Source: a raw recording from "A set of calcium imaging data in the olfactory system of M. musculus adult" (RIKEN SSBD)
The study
In vivo two-photon GCaMP imaging of sensory neurons, their axon terminals in olfactory bulb glomeruli, and mitral/tufted cells, comparing activity during nasal airflow (natural breathing, artificial sniffing or continuous flow) and during odors at several dilutions.

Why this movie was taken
It is one of a series pairing benzaldehyde or valeraldehyde with periodic or continuous airflow. Here the labels indicate benzaldehyde 1:100 with periodic airflow, one artificial sniff per 0.6 s (inferred). The signal is from mitral/tufted cells, probably dendrites in glomeruli (inferred); GCaMP variant not recorded. Both panels show the same 509 x 24 µm strip, 0.66 µm per pixel. Top, gray: fluorescence, fixed contrast, lightly smoothed. Bottom: dF/F against the mean of 47-52 s, blurred by 4 µm: black no change, red +30%, yellow +80%, white +150% or more, blue -25%, cyan -50%. There are 207 frames, 0.106 s apart, each the mean of 3 scans, covering 47.0 to 68.8 s of a 76 s recording. Stimulus times are not recorded; odor onset near 54 s is inferred from other trials in the series. There is no motion or bleaching correction, and detector offset is not subtracted, so shifts or drift can look like signal and dF/F sizes are approximate.

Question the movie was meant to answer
Does mitral/tufted cell fluorescence change with this odor under periodic airflow, and if so where, when and in which direction?

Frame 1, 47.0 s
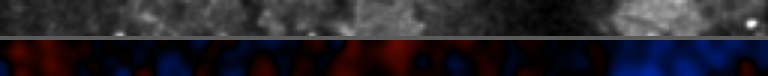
Mitral and tufted cells, the output neurons of the olfactory bulb, are filmed here before the inferred odor onset, and their dendrites are already unevenly loaded with calcium reporter. GCaMP fluorescence is strongest in a compact patch near one end of the strip and in a weaker patch near the middle, separated by a dim gap; these are probably the dendritic tufts of different glomeruli. The small bright spots could be cell bodies or thick processes cut by the focal plane.

In the bulb generally, sensory neurons expressing the same receptor converge on a glomerulus and release glutamate onto these tufts, while periglomerular and short-axon cells inhibit them. Many sensory neurons also respond to airflow pressure, so each sniff can drive the bulb without odor. The experiment asks how benzaldehyde adds to, or suppresses, this sniff-driven activity.

At this moment the brightest tuft sits moderately below its own 47–52 s average, while the middle one is slightly above. The glomeruli are therefore not at a flat rest: calcium may be at a trough of an airflow-linked or spontaneous cycle in one and not the other, though a single frame cannot exclude noise or a small tissue shift.

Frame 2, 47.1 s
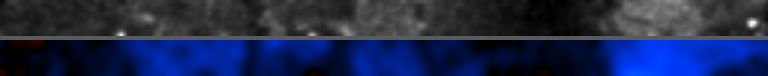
Fluorescence falls together in several tufts within about 0.1 s. The brightest tuft drops from moderately below its 47–52 s average to roughly 25% below, and the middle tuft and the tissue on its far side swing from near or slightly above average to 10–15% below. The dim gap and the end opposite the brightest tuft change much less.

A shared dip before the inferred odor onset would fit the trough between artificial sniffs: sensory input pauses, glutamate release onto the tufts falls, and calcium is pumped out, perhaps helped by periglomerular inhibition. A drop this fast is within reach of a quick variant such as GCaMP6f, which decays in about 150 ms in cortical neurons (PMC7378796), but the variant here is unknown and a small focus shift from pulse or breathing may contribute. Only a repeat at the 0.6 s airflow interval would favor sniff-locked activity.

The fall is shared, yet the middle tuft was still high when the brightest was already low, so it may run slightly later in the same cycle.

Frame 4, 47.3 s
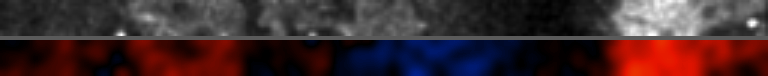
The mitral/tufted dendrites receive a fresh burst of excitation, but not equally in every glomerulus. The brightest tuft, still below average at 47.2 s, jumps to about 30% above it within one frame, and the dendrites beyond the middle tuft rise to perhaps 10% above. The middle tuft instead falls further before recovering only to slightly below average.

An abrupt rise after a shared trough fits a synchronous volley of glutamate from airflow-sensitive sensory axons, opening receptors and voltage-gated calcium channels in the tufts. The small bright spots and tuft borders stay sharp and in place, which makes a focus shift less likely as the main cause, and no odor is expected yet. One upswing still does not establish a 0.6 s rhythm.

The two tufts differ in phase: the middle one bottoms out about 0.1 s after the brightest one. Its sensory input may arrive later or be weaker, or local inhibition may hold it back.

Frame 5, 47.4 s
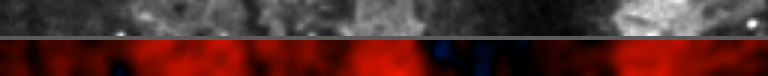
The middle tuft now joins the excitation, about one frame (0.1 s) after the brightest one. Its GCaMP signal swings from slightly below its 47–52 s average to roughly 20–25% above, while the brightest tuft eases slightly from its peak. The dendrites beyond the middle tuft keep climbing to about 15–20%, so most of the strip is now active together.

The rise stops sharply at the middle tuft's edge, and the neighbouring dim gap stays near or just below average. That confinement fits glutamate released within a glomerulus onto its own tuft better than diffuse background light. Bright spots also remain in place, again arguing against a large focus shift.

This supports a later arrival of drive in the middle glomerulus over simply weaker input, since its rise is now comparable. The sensory neurons feeding it may respond to airflow more slowly, or early local inhibition may have delayed its tuft. Whether the lag recurs with each sniff is still untested.

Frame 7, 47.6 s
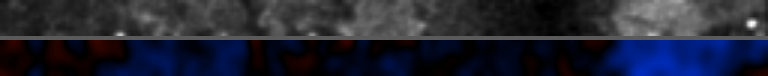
The sniff-like burst of excitation is ending, and the glomeruli leave it in the same order they entered. The brightest tuft falls first, from about 20% above its average to only slightly above at 47.5 s, then to roughly 15% below. The middle tuft stays near 20% for that first step, then drops to just below average. The dendrites beyond it decline through both steps to perhaps 5% below.

A lag of about one frame on both rise and fall favors a shifted drive to the middle glomerulus, probably later or longer sensory input, over early inhibition that merely delays its rise.

The brightest tuft is again well below average and falling, as at 47.0 s, about 0.6 s earlier. This first repeat fits the inferred airflow cycle. Glutamate release probably pauses while calcium is cleared, perhaps aided by inhibition. Steady tuft borders and bright spots give no sign of a large focus shift.

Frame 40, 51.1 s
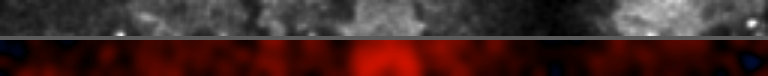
The mitral/tufted cells remain locked to a cycle of about 0.6 s, and the glomeruli keep their order within it. In the latest cycle the brightest tuft reaches its trough at 50.7 s, roughly 30% below average, and jumps to about 30% above at 50.9 s. The middle tuft bottoms out one frame later and peaks at 51.0–51.1 s, so it is still high now while the brightest tuft is already declining.

The brightest tuft's peaks at 47.3 and 50.9 s lie six such cycles apart and are similar in size, with no clear adaptation or drift. The recurring lag makes chance or focus motion an unlikely main cause. It fits sensory axons delivering glutamate at glomerulus-specific times, although local inhibition could also shape each phase.

The dendrites beyond the middle tuft rise early, nearly with the brightest tuft, so timing does not simply follow position. Dips below average are troughs of this sniff rhythm, not evidence of inhibition below rest.

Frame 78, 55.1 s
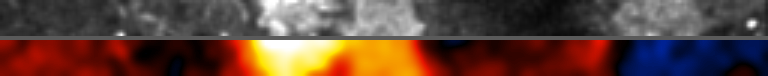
Benzaldehyde has probably reached the nose, and the glomeruli now diverge instead of sharing the sniff burst. The cycle peaking at 54.5–54.6 s was still ordinary. The middle tuft then rose early, reaching about 25% at 54.9 s, when it should have been near its trough, and about 60% by 55.0 s. Its immediate neighbour, on the side away from the brightest tuft, leapt from near average to roughly 80% within one frame and now averages over 110%, with its core at 150% or more. Sensory axons carrying odor-sensitive receptors probably release much more glutamate there.

The brightest tuft was due to peak now but recovered only from −30% to about −10%, and the dendrites beyond the excited neighbour reach just 5–8% instead of their usual 15–20%. Lateral inhibition through short-axon and periglomerular cells could weaken this burst, but delayed or reduced sensory drive, or altered airflow, could too; one weak peak cannot decide. The outermost end of the strip, barely modulated by sniffs until now, goes the other way and is already about 15% up.

My "dendrites beyond the middle tuft" lumped together at least two territories: the strongly excited neighbour and a farther one whose burst was cut by more than half.

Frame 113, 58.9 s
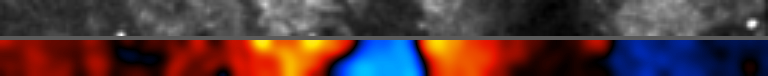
Benzaldehyde now seems to hold the mitral/tufted cells in a lasting pattern of excitation and suppression. The middle tuft slid from 60% at 55.2 s through its average near 55.9 s to about −38%, deeper than its sniff troughs, with almost no sniff bursts on the way. A smooth fall after strong excitation fits sensory neurons losing output through adaptation or depolarization block, which silences cells lacking a cAMP buffer (PMC7198493). Periglomerular or short-axon GABA could contribute, although suppressed tuft calcium elsewhere nearly always came with reduced glutamate (PMC8059884).

Its excited neighbour peaked near 120% at 55.5 s and now cycles between about 45 and 70%. The near part of the dim gap began to rise only at about 56.0 s, as the middle tuft fell below average, and is now similarly excited, so my "dim gap" hid a late-responding territory. Both peak near 58.5 s, when the brightest tuft is at its −40% trough. That tuft keeps its sniff rhythm, but its peaks reach only about −8% instead of nearly +30%, which strengthens the case for sustained suppression or weakened drive over one weak burst. The outermost end surged to about 40% at 55.4–56.0 s, then settled to bursts near 20%. Opposite changes at sharp borders argue against bleaching or a uniform focus shift.

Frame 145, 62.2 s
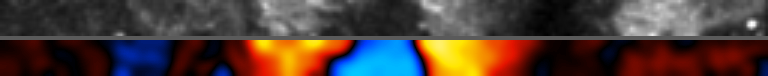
Benzaldehyde delivery probably ends at about 61.0 s, because several territories change state together within two or three frames. The brightest tuft, whose previous burst stopped at −4%, jumps from −25% to +12% in one frame, and its peaks return to 15–20%. The farther dendrites surge to nearly 30% at 61.3 s, above their pre-odor bursts, while the outermost end falls to its average by 61.5 s. The weakened outer bursts therefore probably depended on odor being present: lateral inhibition may have lifted, or sensory drive recovered.

The middle tuft is not released. It stays near −41% with almost no sniff modulation, so a general airflow failure cannot explain its silence. Sensory neurons failing to fire would fit, as would local GABA release; GCaMP near its floor could also hide small bursts.

The two excited territories outlast the switch but change character. Until 61.0 s both followed each sniff strongly, the neighbour between about 40 and 75% and the near part of the former gap between 40 and 66%, peaking about 0.3 s after the brightest tuft. The former gap then rises to 70–78% and nearly loses its rhythm, while the neighbour's swings shrink around 50–60%. Odor-driven, sniff-timed inhibition may have carved the gap's dips; its end would leave a steadier after-response.

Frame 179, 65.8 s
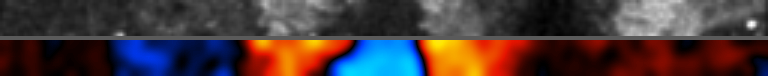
Benzaldehyde's split pattern persists and fades only slowly about 5 s after the probable end of odor, while airflow still drives the outer glomeruli. The brightest tuft swings from about +18% to −28% around its pre-odor average within one cycle, and most of the farther dendrites still burst about one frame later. The middle tuft stays near −42% with no clear sniff modulation. Bleaching alone would not spare the neighbouring tufts, so silent sensory input or lasting local inhibition remains likely.

The near part of the former gap has eased from about 73% to 55–60%, and the excited neighbour from about 50% to 40%. The neighbour still swings with each sniff, from about 30 to 45%, lowest during the outer bursts. Partial adaptation of sensory neurons or clearance of residual odor could explain the easing.

My "farther dendrites" hid another territory: a patch that no longer rises above average when its surroundings burst, moving between roughly −4% and −18%. Its peaks have slid from about +4% at 62.6 s, and the adjoining dendrites' peaks have also fallen, from about 22% to 15%. A second, weaker suppressed glomerulus is possible, but part of the slide may simply be a fading rebound after odor.

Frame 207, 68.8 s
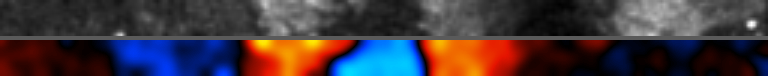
Benzaldehyde's pattern has now outlasted the probable odor end at 61.0 s by nearly 8 s, with little further recovery; most of the difference from 65.8 s is sniff phase. The middle tuft stays near −41% with almost no modulation, while the near part of the former gap remains about 45–60% above its average. The brightest tuft still jumps within one frame to about +15% at 68.3 s, falls to about −30% by 68.7 s, then rebounds.

The excited neighbour keeps cycling out of step: it dips to roughly 25% at 68.4–68.5 s, during the outer bursts, and recovers to about 43% near the brightest tuft's trough. Because the lag persists after the probable end of odor, slow transduction of each new odor puff is a weaker explanation unless odor remains in the nose. Sniff-timed inhibition could carve the dip, or each airflow pulse could push already depolarized sensory neurons toward block. The outermost dendrites peak at 68.5 s, two frames after the brightest tuft, so phases span much of the cycle. Opposite swings argue against uniform focus motion. Odor thus changes both level and timing by glomerulus, though its exact end is inferred.

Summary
Mitral and tufted cells take glutamate from sensory axons in glomeruli, while local interneurons inhibit them. From 47 to about 54.6 s, their tufts showed calcium bursts every 0.6 s, matching the inferred artificial sniffs; a continuous-airflow trial in the series lacks this cycle before odor. The brightest tuft led and the middle tuft followed by about one frame.

Near 54.9 s, probably as benzaldehyde arrived, this shared rhythm split. The middle tuft rose to about 60%, and its neighbour averaged nearly 120%, with its core at 150% or more. The middle tuft then fell smoothly, crossed its average near 55.9 s and reached about −40% by 59 s, where it stayed. The former dim gap joined from about 56 s, and the outermost end rose briefly to 40%. The brightest tuft's bursts peaked below average throughout.

At about 61.0 s, probably odor offset, the brightest tuft's bursts recovered at once, the farther dendrites overshot and the outermost end fell. The two excited territories and the silent middle tuft persisted to 68.8 s. Persistent glutamate drive with lost sensory input or local inhibition could produce this; the movie cannot separate them.

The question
Answered for where, when and direction. Two regions flanking the middle tuft rise, starting near 55.0 and 56 s, and remain raised; the middle tuft rises briefly, then falls below its former sniff troughs; the outer tufts keep their airflow rhythm, but the brightest and farther ones are weakened from 55 to 61 s. Compare 47.4 and 51.1 s with 58.9, 62.2 and 68.8 s; the raw fluorescence shows the same reversal. A second benzaldehyde trial repeats all of this, including the switch at 61 s, and valeraldehyde gives a different, mostly reversible pattern, so drift or bleaching is an unlikely main cause. Odor timing is unrecorded and no blank trial was examined. Percentages are approximate.

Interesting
1. The middle tuft is excited before it is suppressed, and stays silent after odor ends. Its sensory axons may enter depolarization block or adapt, or inhibition may overtake early drive. In other work suppressed tuft calcium nearly always came with reduced glutamate (PMC8059884), which favors lost input. The reversal is clear and repeats, its cause uncertain. Imaging sensory terminals alongside the tufts, across dilutions and with GABA receptors blocked, would separate these.

2. The brightest tuft and farther dendrites are released within a few frames at 61.0 s, while the central pattern continues for nearly 8 s. Odor-dependent lateral inhibition or competition at airflow-sensitive receptors could account for the quick part; retained odor or sustained depolarization for the slow part. The switch is secure, its link to odor offset likely. Recorded valve timing and varied odor durations would test it.

3. From about 56.5 s the excited neighbour peaks roughly half a cycle after the brightest tuft, having lagged it by under 0.1 s before odor. The former gap does the same until 61.0 s, then nearly loses its rhythm. Sniff-timed inhibition, slow transduction or airflow pushing depolarized sensory neurons toward block could shift the phase. The lag is secure in two trials despite about six frames per cycle. Recorded airflow and varied sniff rates would show whether it is a fixed time or a fixed phase.

